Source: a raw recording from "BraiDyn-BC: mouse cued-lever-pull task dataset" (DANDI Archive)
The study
The collection links cortex-wide activity to movement and to behavioural change over 15 sessions in which 25 water-restricted, head-fixed mice learn to pull a lever with the right forelimb within 1 s of a tone, for water.

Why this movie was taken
One of many recordings, not chosen for its content; training day 1, awake male VG1-GC#117 (VGluT1-Cre::Ai162, 193 days). GCaMP6s in excitatory neurons reports population calcium, not single cells, through intact skull. Olfactory bulbs top, visual cortex bottom, left hemisphere left. Left panel: blue-excited fluorescence, fixed contrast. Right: blue minus violet dF/F against each pixel's 25th percentile in this clip, -5.0% (black) to +27.9% (white), brighter = more active; some blood-flow signal remains on vessels. 199 frames, 0.3 s apart, each averaging 9 raw frames, 0-59.4 s; brief events are blurred. No scale. Tones followed by successful pulls: 3.8, 36.0, 59.2 s; water: 3.9, 36.3 s. Pull bouts: 0.0, 3.9-6.3, 8.8-9.8, 11.4-12.4, 15.0-15.5, 18.3-18.7, 21.5-21.9, 24.5-24.9, 27.5-27.9, 30.5-32.1, 36.3-40.2, 42.1-43.3, 45.7-46.1, 48.8-49.2, 52.2-53.3, 55.5-55.8 s. Licks accompany most bouts; longest 4.0-5.7 and 36.3-38.3 s.

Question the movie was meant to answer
Does activity across dorsal cortex change around tones, pulls, licking and water, or between them, and if so where and when?

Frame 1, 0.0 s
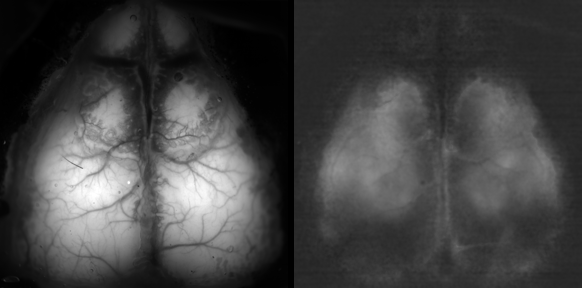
Excitatory neurons across the mouse's dorsal cortex carry GCaMP6s, which brightens as calcium enters active cells, so each patch pools the activity of many cell bodies and their processes. Frontal and motor areas help plan and drive forelimb and tongue movements, somatosensory areas behind and lateral to them receive touch and limb feedback, and visual and retrosplenial areas lie further back. Callosal connections and shared arousal inputs normally couple the hemispheres. The experiment asks how these areas respond to tone, right-forelimb pull, licking and water on the first training day, when the tone probably has little learned meaning.

The clip opens during a pull, before any tone, and the cortex is already moderately active: frontal-motor and somatosensory territory on both sides sits above its own low-activity baseline, while posterior visual cortex, medial cortex and the olfactory bulbs stay near theirs. The left side, contralateral to the pulling limb, looks slightly more broadly active, but the pattern is largely bilateral. That fits movement with its sensory feedback, although general arousal could contribute, and one frame cannot show whether activity preceded the pull. The bright lines along the midline sinus and a posterior vein are probably residual blood-flow signal rather than neuronal firing.

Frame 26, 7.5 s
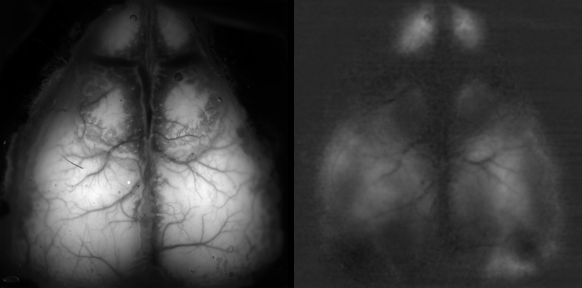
Cortical excitatory neurons switch between quiet and widespread activity with the animal's behaviour, and different areas do so at different times. After the opening pull, limb and trunk somatosensory cortex on both sides brightens to a peak at 0.6 s (about 17% left, 13% right) while frontal-motor activity is already dropping, possibly reflecting posture or limb feedback; it is fading by 1.2 s, just after the olfactory bulbs peak. By 2.4-3.6 s the dorsal cortex is near or below baseline, darkest in that same somatosensory territory, perhaps from reduced firing or imperfect blood correction.

After the tone, pull and water, frontal-motor and lateral, probably mouth-related, somatosensory cortex are strongly active in both hemispheres by 4.5 s (15-20%), fitting licking and reaching; these overlap too closely to separate from the tone. At 6.3 s limb-trunk cortex is stronger on the right (about 18% against 13%), ipsilateral to the pulling limb, while mouth-related cortex is at least as active on the left, so right-forelimb feedback alone cannot explain the pattern. Limb cortex is fading by 7.5 s, while the olfactory bulbs, rising since 6.3 s, stay bright, perhaps with sniffing. A right visual patch, present since 4.2 s, is weakening but still has no left counterpart.

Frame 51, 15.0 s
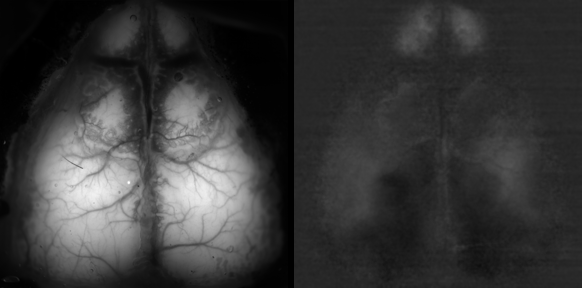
Cortical excitatory neurons activate broadly around pulls that have neither tone nor water, so neither is needed. The cortex is quiet at 8.7 s, just before a pull; by 9.9 s, as that pull ends, limb and trunk somatosensory cortex is active on both sides, along with left posterior-lateral, probably visual, cortex. The right visual patch has faded, so these one-sided visual signals are transient.

At the next pull's onset, 11.4 s, activity is modest and diffuse. It is much stronger at 12.6 s, across frontal-motor and somatosensory cortex bilaterally, fitting movement, limb feedback, licking and arousal together; GCaMP6s also lags and prolongs firing. By 13.8 s frontal and lateral areas have dropped while limb somatosensory cortex stays weakly active, perhaps from lingering feedback.

A further pull begins at 15.0 s with left limb-trunk cortex dim again, as at 3.6 and 8.7 s: possibly a recurring quiet state before pulling, or blood-signal undershoot. The olfactory bulbs trail the cortex: they stay near 11% until 10.8 s, after frontal cortex has fallen below baseline, peak again at 13.2 s as the next surge fades, and are back at baseline by 14.4 s. Sniffing after the movement could drive this delay.

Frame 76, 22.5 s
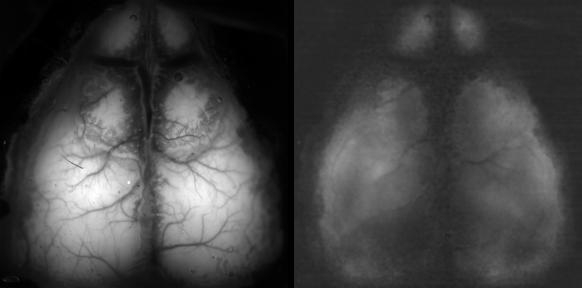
Cortical excitatory neurons repeat an active-quiet cycle with self-paced pulls about 3 s apart, without tone or water. Frontal-motor and somatosensory cortex is broadly active in both hemispheres during the 18.3-18.7 s pull, and somatosensory cortex is prominent 0.6-0.7 s after the neighbouring pulls (16.2 and 22.5 s). This fits movement, licking and limb feedback, prolonged by slow GCaMP6s decay. Left limb-trunk cortex, contralateral to the pulling limb, is stronger at 18.9-19.2 and 22.5 s but not at 16.2 s.

Between pulls, activity falls unevenly: small limb-trunk patches outlast the rest at 17.4 s, perhaps from hindlimb or postural feedback. Posterior-lateral visual cortex is active on both sides at 20.1 s but only on the left at 21.3 s. Most cortex is quiet at 21.3 s, just before pulling, but limb-trunk cortex is not selectively dark, weakening the idea of a local pre-pull dip.

The olfactory bulbs peak at 16.2 and 19.5 s, each about 1.2 s after a pull begins, and are rising again at 22.5 s. They are therefore low early in a surge (18.6 s) and high as the cortex goes quiet (20.1 s), which fits a drive that follows each pull, perhaps sniffing, better than one unrelated to it.

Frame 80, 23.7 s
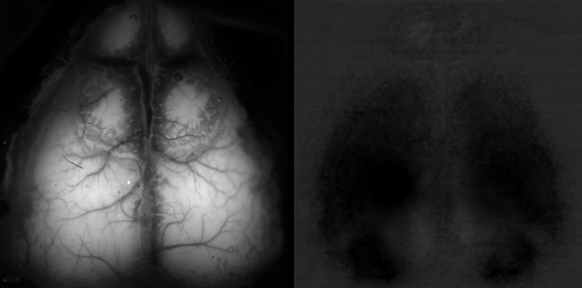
Cortical excitatory neurons fall from broad activity to a deep quiet state between pulls, but retrosplenial cortex does not follow. Frontal-motor and somatosensory activity fades on both sides by 22.8 s, lateral forelimb- or mouth-related patches linger to 23.1 s, and most of the cortex is below baseline at 23.4 s, about 1.5 s after the last pull. Retrosplenial cortex brightens on both sides of the midline as the rest darkens, peaks at 23.4 s and has largely faded by 23.7 s. This is probably a brief internally driven or movement-offset state; because it is symmetrical and spreads beyond the vessels, blood flow alone is a less likely cause.

Left limb-trunk cortex darkens first as a focal spot at 23.1 s, along with right visual cortex, then the spot widens. This revives the recurring local dip I had discounted, though delayed blood inflow after activity could deepen it. The olfactory bulbs stay high through 23.1 s, then drop too, so they are not simply opposite to cortex.

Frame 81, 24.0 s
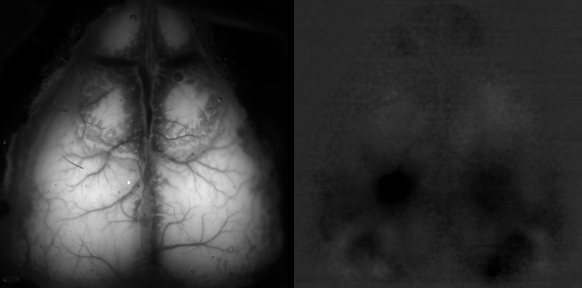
Excitatory neurons begin to leave the quiet state about 0.5 s before the next pull (24.5 s), starting at the front of the cortex. Frontal-motor cortex rises on both sides from below baseline to slightly above it, a little more on the right, ipsilateral to the pulling limb. This could be early movement preparation, but a small rise on both sides fits unrecorded facial or postural movement, or returning arousal, equally well.

Limb-trunk somatosensory cortex does not join in. The surrounding cortex recovers, leaving a compact dark spot on the left and a fainter, mirror-placed one on the right, so the dip is two-sided but deeper opposite the pulling limb. Its confinement to matching areas suggests a regional drop in firing, perhaps while limbs and trunk are still, though uncorrected blood inflow remains possible.

Visual cortex recovers partly on the left but stays low on the right. The residual retrosplenial activity fades, and the olfactory bulbs fall below baseline as frontal cortex rises.

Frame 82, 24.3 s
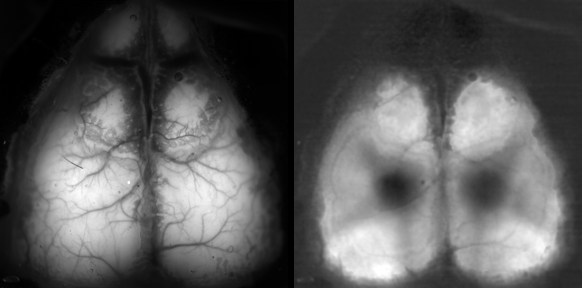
Excitatory neurons across most of the dorsal cortex now activate together within one 0.3 s step, as the pull at 24.5 s approaches. Frontal-motor and visual cortex become strongest on both sides, while lateral and medial cortex rise less. Frontal cortex had led slightly at 24.0 s, but right visual cortex goes from well below baseline to among the most active areas, so this is not simply motor preparation. A shared arousal or behavioural-state drive fits better. The load sensor shows little body movement around this time (0.4 of the session average over 24-26 s), so a large whole-body movement is unlikely, though facial movement was not measured; averaging may also blend in the pull's onset. The surge is too fast for blood flow alone, and the olfactory bulbs stay low, which argues against a general change in light.

Limb-trunk somatosensory cortex largely holds out: both mirror-placed spots rise a little, but the left stays deeper. That strengthens the case for a regional dip before pulling, perhaps through local inhibition or little limb feedback before movement, although residual blood signal could deepen it.

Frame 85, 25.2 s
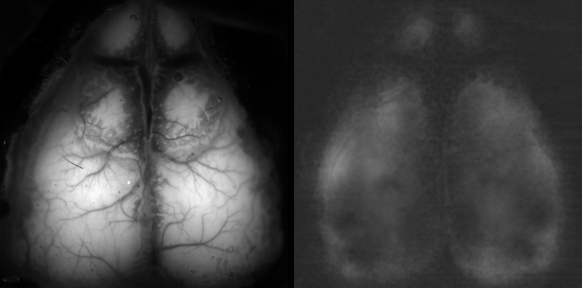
Cortical excitatory neurons drop out of the shared surge while the pull (24.5-24.9 s) is under way. Visual and medial cortex fade fastest from 24.6 s and are near baseline by 25.2 s, when lateral frontal cortex is still at 7-8%, under half its peak. The mouse therefore executes this pull without sustained cortex-wide activity, which makes the surge more like a brief state change or movement-initiation signal than a continuous motor command. With slow GCaMP6s, such a fast fall implies that firing fell soon after the peak, perhaps through recurrent inhibition or loss of shared drive.

Limb-trunk somatosensory cortex moves the other way: both dark spots rise as their surroundings fall, the right staying shallower, and they nearly merge with them by 24.9 s. Limb feedback or release from inhibition could explain this, and recovery within 0.6 s makes slow blood inflow a less likely sole cause.

Left lateral somatosensory cortex, probably mouth- or whisker-related, stays the most active area (about 11% at 25.2 s), fitting the lick at 24.7 s. The olfactory bulbs rise above baseline as cortex quiets, again following the movement with a delay.

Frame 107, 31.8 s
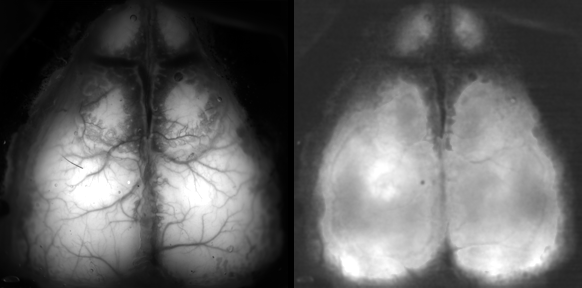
Excitatory neurons keep cycling with the roughly 3 s pull rhythm, then activate far more strongly during the longer 30.5-32.1 s pull. Nearly the whole cortex is deeply quiet at 26.4 s, and by 27.3 s frontal-motor cortex has recovered while mirror-placed limb-trunk spots stay dark, deeper on the left. At 27.6 s, as a brief pull begins, frontal cortex surges on both sides (about 18%) with visual cortex mainly on the right (16% against 7%), while limb-trunk cortex barely joins. The spots return at 29.7 s with low olfactory bulbs and active lateral visual patches, so this is a recurring state. Regular pulling means it could equally follow the previous pull or precede the next.

At 30.6 s frontal-motor cortex leads on both sides while the left spot is still dim. Visual and retrosplenial cortex stay near baseline until 31.2 s, then switch on by 31.8 s, when the whole dorsal cortex is active, strongest in left limb somatosensory cortex, around the former dark spot, and in visual cortex bilaterally (about 24%). The left focus fits right-limb feedback; the late visual recruitment suggests arousal added near the end of the pull. The olfactory bulbs now rise too, perhaps with sniffing.

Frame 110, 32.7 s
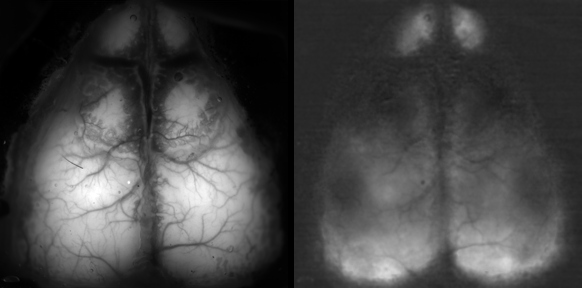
Cortical excitatory neurons shut down from front to back as the long pull ends at 32.1 s. Frontal-motor activity is already falling on both sides at 32.1 s, and by 32.7 s lateral frontal cortex is at baseline and medial frontal cortex only slightly above it. That fits the end of the movement, with slow GCaMP6s decay smoothing a sharper drop in firing; the last lick contact was at 30.8 s, so licking does not set this timing.

Left limb somatosensory cortex fades more slowly, and its active zone shrinks from a broad forelimb-hindlimb area to a small posterior-medial focus, probably hindlimb or trunk. Feedback from posture may outlast that from the right forelimb. Lateral, probably whisker-related, cortex becomes the dimmest posterior territory on both sides.

Visual cortex, the last area to join, stays clearly active bilaterally (14% at 32.7 s), and the olfactory bulbs go on rising to a peak at 32.4 s, so the shared surge ends area by area. Lingering arousal or sniffing could sustain them. Delayed blood inflow, suggested by vessels standing out darker, may exaggerate the decline, but alone would not readily explain this sequence.

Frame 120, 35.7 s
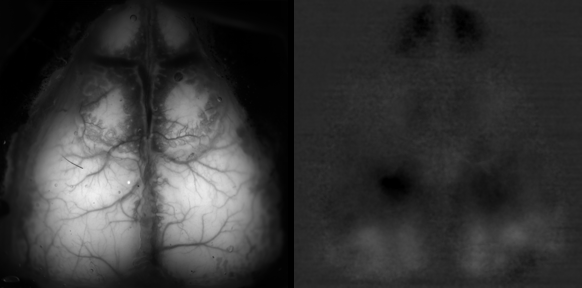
Cortical excitatory neurons settle into quiet wakefulness after the long pull, but the cortex keeps reshuffling rather than staying silent. Lateral frontal and somatosensory cortex falls below baseline by 33.0-33.3 s while visual and retrosplenial activity lingers, and most areas are near baseline by 33.6 s. At 33.9 s frontal-motor and lateral, probably whisker- or mouth-related, cortex rises modestly on both sides (about 6-8%) without a recorded pull or lick, perhaps with facial movement or spontaneous network activity, and it is already halving at 34.2 s.

Mirror-placed limb-trunk spots dip as that rise fades, deeper on the left, about where activity had outlasted the pull. Post-activity suppression or blood inflow could explain that, but the left spot is deep at 34.8 s, shallow at 35.1 s and deep again at 35.7 s, too fast for slow blood flow alone. Body movement is among the lowest in the clip at 34-36 s (0.1 of the session average), which supports a quiet-limb state better than a timed pre-pull signal; in another self-paced lever task mice also moved less in the seconds before pulling (PMC9671502).

Visual cortex, low at 35.1 s, rebounds bilaterally by 35.7 s, before the tone, so the sound did not trigger it. The olfactory bulbs drop below baseline by 33.9 s and stay there, possibly with less sniffing.

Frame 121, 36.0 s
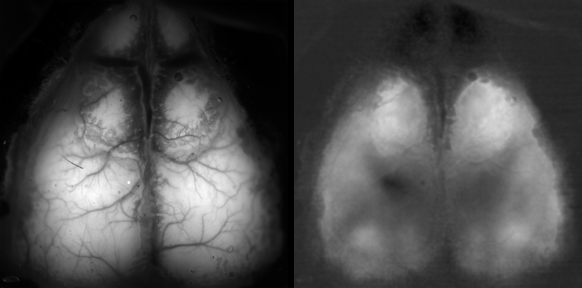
Excitatory neurons across both hemispheres switch on together within one 0.3 s step, around the tone (36.0 s) and just before the rewarded pull (36.3 s). Frontal-motor cortex jumps from near baseline to the most active area, slightly more on the right, ipsilateral to the pulling limb. Lateral, probably whisker- and mouth-related, cortex and lateral visual patches also rise, whereas medial posterior cortex rises less.

The tone could have triggered this through auditory or arousal pathways, but a similar surge came before the untoned pull at 24.5 s. Shared arousal and movement initiation, with orofacial movement, therefore explain it equally well. Averaging could also blend tone response with early movement.

Mirror-placed limb-trunk areas join only weakly: the left spot rises from well below baseline yet remains the dimmest, so limb feedback has probably not yet arrived, or local inhibition persists. The olfactory bulbs stay low, again arguing against a general light change.

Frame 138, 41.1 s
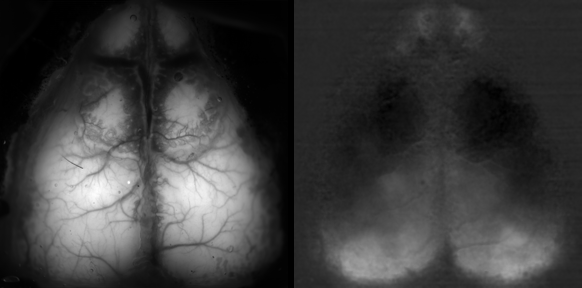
Excitatory activity moves from frontal to limb and then visual cortex as the mouse pulls, drinks and stops. The frontal surge peaks at 36.3 s, as the pull starts and water arrives, reaching at least 28% on both sides, its strongest so far. By 36.9 s lateral frontal and mouth-related somatosensory cortex remains strong while medial frontal cortex has halved, fitting licking and reaching. Lateral frontal activity is down to about 10% by 37.8 s, although licking continues to 38.3 s, so it is not a steady readout of licking.

The mirror-placed limb-trunk areas, dark before the pull, reach 16-17% by 36.9 s and are the most active areas at 37.8-38.4 s, still raised at 40.2 s. This reversal, with body movement well above average at 38-40 s, favours limb and postural feedback; activity on both sides means more than the right forelimb is involved.

As pulling ends at 40.2 s, visual and retrosplenial cortex switch on together within 0.3 s (visual from about 2% to 13%) and the olfactory bulbs peak, perhaps with sniffing. By 41.1 s frontal-motor cortex is below baseline while visual cortex is still active bilaterally. Visual cortex also joined late in the previous, unrewarded long pull, so water is not needed; arousal as movement stops may drive it, and delayed blood inflow may deepen the frontal dip.

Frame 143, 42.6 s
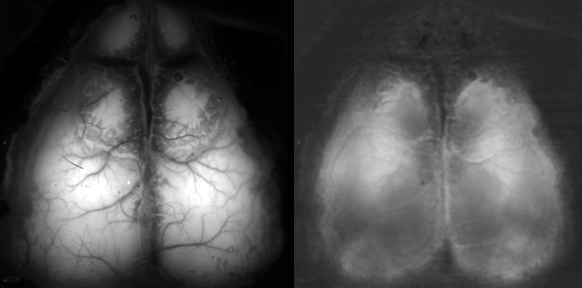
Excitatory neurons pass through a brief, nearly uniform quiet state, then switch on across both hemispheres as the mouse pulls again without a tone. Frontal-motor cortex recovers from its deep dip within 0.6 s while visual activity wanes, leaving most areas near baseline by 41.7-42.0 s. Such a quick recovery makes slow blood inflow an unlikely sole cause of that dip.

Unlike at 24.3 s, strong activation does not come before the pull (42.1 s): at 42.0 s frontal cortex has barely risen, and the broad surge appears at 42.3 s. A large early surge is therefore not required for pulling. By 42.6 s forelimb and neighbouring lateral somatosensory cortex is strongest on both sides, with anterior-lateral frontal cortex, fitting movement and sensory feedback, probably with licking. Medial frontal and posterior-lateral, perhaps whisker-related, cortex joins less. No compact mirror-placed limb-trunk spots precede this pull, only diffuse posterior-lateral dimming, so that dip is not obligatory.

The olfactory bulbs fall at 41.7 s, before the surge, and are recovering by 42.6 s, perhaps following sniffing.

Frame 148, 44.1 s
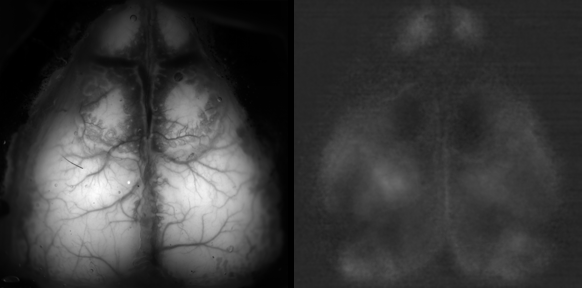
Excitatory activity narrows from a two-sided surge to a left limb somatosensory focus as the pull ends (43.3 s). At 42.9 s forelimb and neighbouring cortex is strongly active in both hemispheres (18-19%), then activity shifts slightly backward and medially, toward probable hindlimb or trunk cortex. From 43.2 s the left side, opposite the pulling limb, is modestly ahead, and the difference grows as activity fades (about 12% against 8% at 43.8 s). Right-limb feedback fits this better than shared arousal, though posture may contribute.

Most areas lose activity rapidly from 43.5 s, and medial frontal-motor cortex, weakest of the front during the surge, is back at baseline on both sides by 44.1 s. The left focus survives, dimmer, with a faint right counterpart and weak lateral visual patches. Frontal cortex again shuts down before limb cortex, without water and after only a 1.2 s pull, but visual cortex shows no late surge this time; slow GCaMP6s decay alone would not readily explain such regional differences.

The olfactory bulbs, near baseline at 42.9 s, rise from 43.2 s, peak at 43.5-43.8 s and stay raised as cortex quiets, again trailing the surge and fitting sniffing after the movement.

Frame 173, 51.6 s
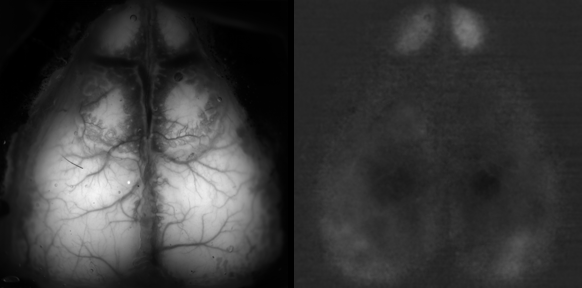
Cortical excitatory neurons return to the roughly 3 s cycle, but different areas dominate each time. The cortex is mostly quiet at 45.3 s, apart from visual patches on both sides, and is broadly active at 46.5 s, 0.4 s after a brief pull, with a left limb-trunk focus that fits right-limb feedback. As the next pull ends at 49.2 s, anterolateral frontal and lateral somatosensory cortex is strongest on both sides, probably reflecting limb and orofacial movement. By 50.4 s that frontal zone has faded, while smaller medial frontal patches and posterior cortex are active, so the frontal shutdown is not uniform.

Mirror-placed limb-trunk dips are absent at 45.3 s, although body movement is minimal at 44-46 s (0.1 of the session average), so stillness alone does not produce them. They return, shallow, at 51.3-51.6 s, before the next pull. The right dip is now the more compact and darker, so the earlier left bias is not fixed, weakening any specific link to the pulling limb.

The olfactory bulbs, low at 49.2 s, surge to their strongest level so far at 50.1-50.7 s, higher on the right (about 18% against 14%), as cortex fades, and remain raised at 51.6 s, possibly with sniffing; low bulb activity therefore need not accompany the dips, as it did at 29.7 s.

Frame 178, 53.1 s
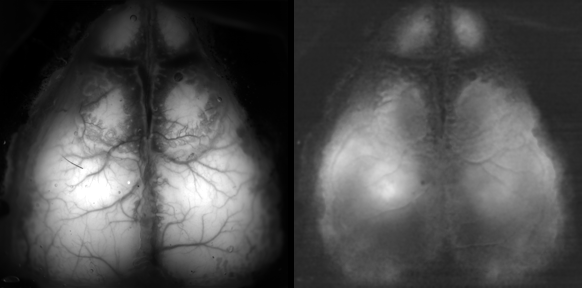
Excitatory neurons move from quiet to a surge on both sides, which then becomes concentrated opposite the pulling limb. The quiet state deepens at 51.9 s, when frontal and somatosensory cortex falls below baseline on both sides and absorbs the limb-trunk dips. Most areas are near baseline as the pull starts at 52.2 s. By 52.5 s lateral frontal and somatosensory cortex has switched on in both hemispheres, so, as at 42.3 s, the strong activation follows pull onset.

Left limb somatosensory cortex then keeps climbing while the right rises less. By 53.1 s, with the pull still under way, its brightest focus sits about where the left dip was. This repeats the left dominance of 43.2 s and fits right-limb feedback, building as GCaMP6s accumulates calcium. The right dip was darker, yet the left activates more, so dip depth does not predict the response. Medial frontal and visual cortex join weakly.

The olfactory bulbs fall from 52.2 s, the left more completely, and recover by 53.1 s, perhaps with changing sniffing.

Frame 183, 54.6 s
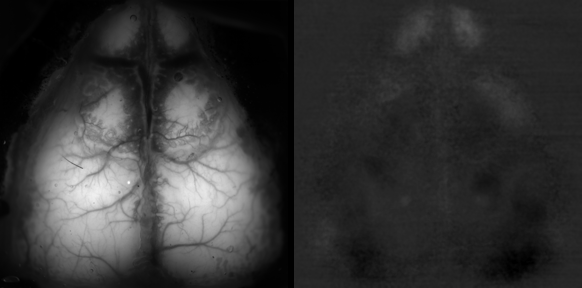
Excitatory neurons reach the peak of this surge just as the pull ends (53.3 s), then fall silent across the cortex within about a second. At 53.4 s the left limb somatosensory focus is at its strongest (about 24%) and visual cortex joins abruptly on both sides. That late visual recruitment fits a shared arousal or body-movement drive added to right-limb feedback, and the load sensor does show strong body movement over 52-54 s (1.7 times the session average).

Frontal-motor activity fades first. At 54.0 s left limb somatosensory cortex and visual cortex are still weakly active, but by 54.6 s visual cortex is the deepest below baseline, especially on the right. Visual activity therefore does not always linger after a pull, perhaps because arousal falls faster here.

The right limb-trunk dip returns at 54.3 s. By 54.6 s the left has a shallower dim spot too, but further forward and lateral, nearer forelimb cortex, so the two are not a mirror pair. The right is darker although the left had been far more active, which argues against suppression or blood inflow simply scaled to prior activity. Small mirror-placed spots behind and medial to them stay faintly raised, probably hindlimb or trunk feedback. The olfactory bulbs peak as the surge ends, decline more slowly than cortex and remain above baseline.

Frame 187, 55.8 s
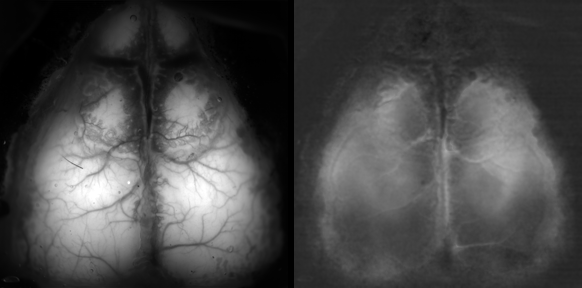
Excitatory neurons sink into a deeper quiet state, then re-engage from limb-trunk cortex before the whole front half of the cortex surges. At 54.9 s frontal-motor and lateral somatosensory cortex falls below baseline on both sides, and the olfactory bulbs drop abruptly too, so their slow decline ends here. By 55.2 s, about 0.3 s before the pull, a left hindlimb- or trunk-related patch brightens slightly (about 2%), with a fainter right counterpart. Feedback from the recorded pull cannot explain that early rise; a small postural adjustment might, but the load sensor registers very little body movement over 54-56 s (0.1 of the session average).

Activity spreads modestly at pull onset (55.5 s), then surges by 55.8 s across lateral frontal and somatosensory cortex, a little more in right forelimb cortex, ipsilateral to the pulling limb. The left dominance seen at 43.2 and 53.1 s is therefore not fixed. With so little body movement, shared arousal or orofacial movement, including the lick at 55.7 s, fits this surge better than whole-body movement. Visual cortex, below baseline at 54.9-55.2 s and on the right until 55.5 s, joins only weakly, as does medial frontal cortex.

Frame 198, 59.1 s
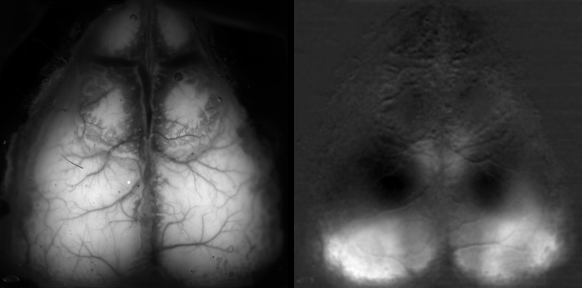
Excitatory neurons leave the surge and enter the most regionally divided state so far, with visual cortex intensely active while limb-trunk cortex is deeply quiet. The surge persists at 56.4 s, stronger on the right, then collapses by 57.0 s, leaving a weak left limb-trunk focus. Paired limb-trunk dips replace it by 57.6 s and deepen through 58.5 s, with no recorded pull and almost no body movement at 58-60 s, fitting still limbs or local inhibition; delayed blood inflow may contribute.

Visual cortex activates mainly on the left at 57.6 s (about 16%), falls slightly below baseline on both sides by 58.5 s, then surges bilaterally by 59.1 s (about 22% left, 17% right). Right lateral visual cortex is already rising at 58.8 s, before the tone (59.2 s), so the tone did not start the burst, although the 59.1 s averaging window may include it. Frontal-motor cortex, modestly raised at 57.9 s, does not join, so this is not the usual shared surge; spontaneous visual activity, eye movement or unrecorded visual input could explain it. A medial patch ahead of the dips also rises, although slight brain movement complicates the vessel-rich front.

The olfactory bulbs peak at 57.0 s, as cortex quiets, then drop below baseline.

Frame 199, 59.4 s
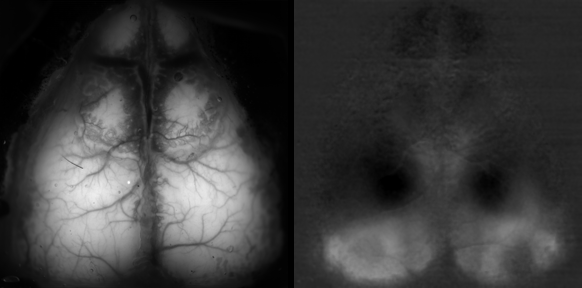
Visual cortex drops out of its burst as quickly as it entered, losing about 60% of its signal on the left and 70% on the right in 0.3 s, so its excitatory neurons fired briefly rather than settling into a sustained state. The loss is uneven: a right posterior patch falls close to baseline inside a still-active surround, and the left centre is slightly dimmer than its rim. Primary visual cortex may be quieting before neighbouring higher visual areas.

Frontal-motor cortex stays near baseline although the tone (59.2 s) has probably now sounded. The tone alone therefore does not reliably trigger a rapid frontal surge, which favours movement or arousal as the source of the 36.0 s surge; a later response could fall after the clip ends.

The paired limb-trunk dips persist, the left one slightly deeper, fitting limbs not yet moving. The medial patch ahead of them fades but remains as vessel-edge distortion subsides, so brain movement alone is unlikely to explain it. The olfactory bulbs stay low.

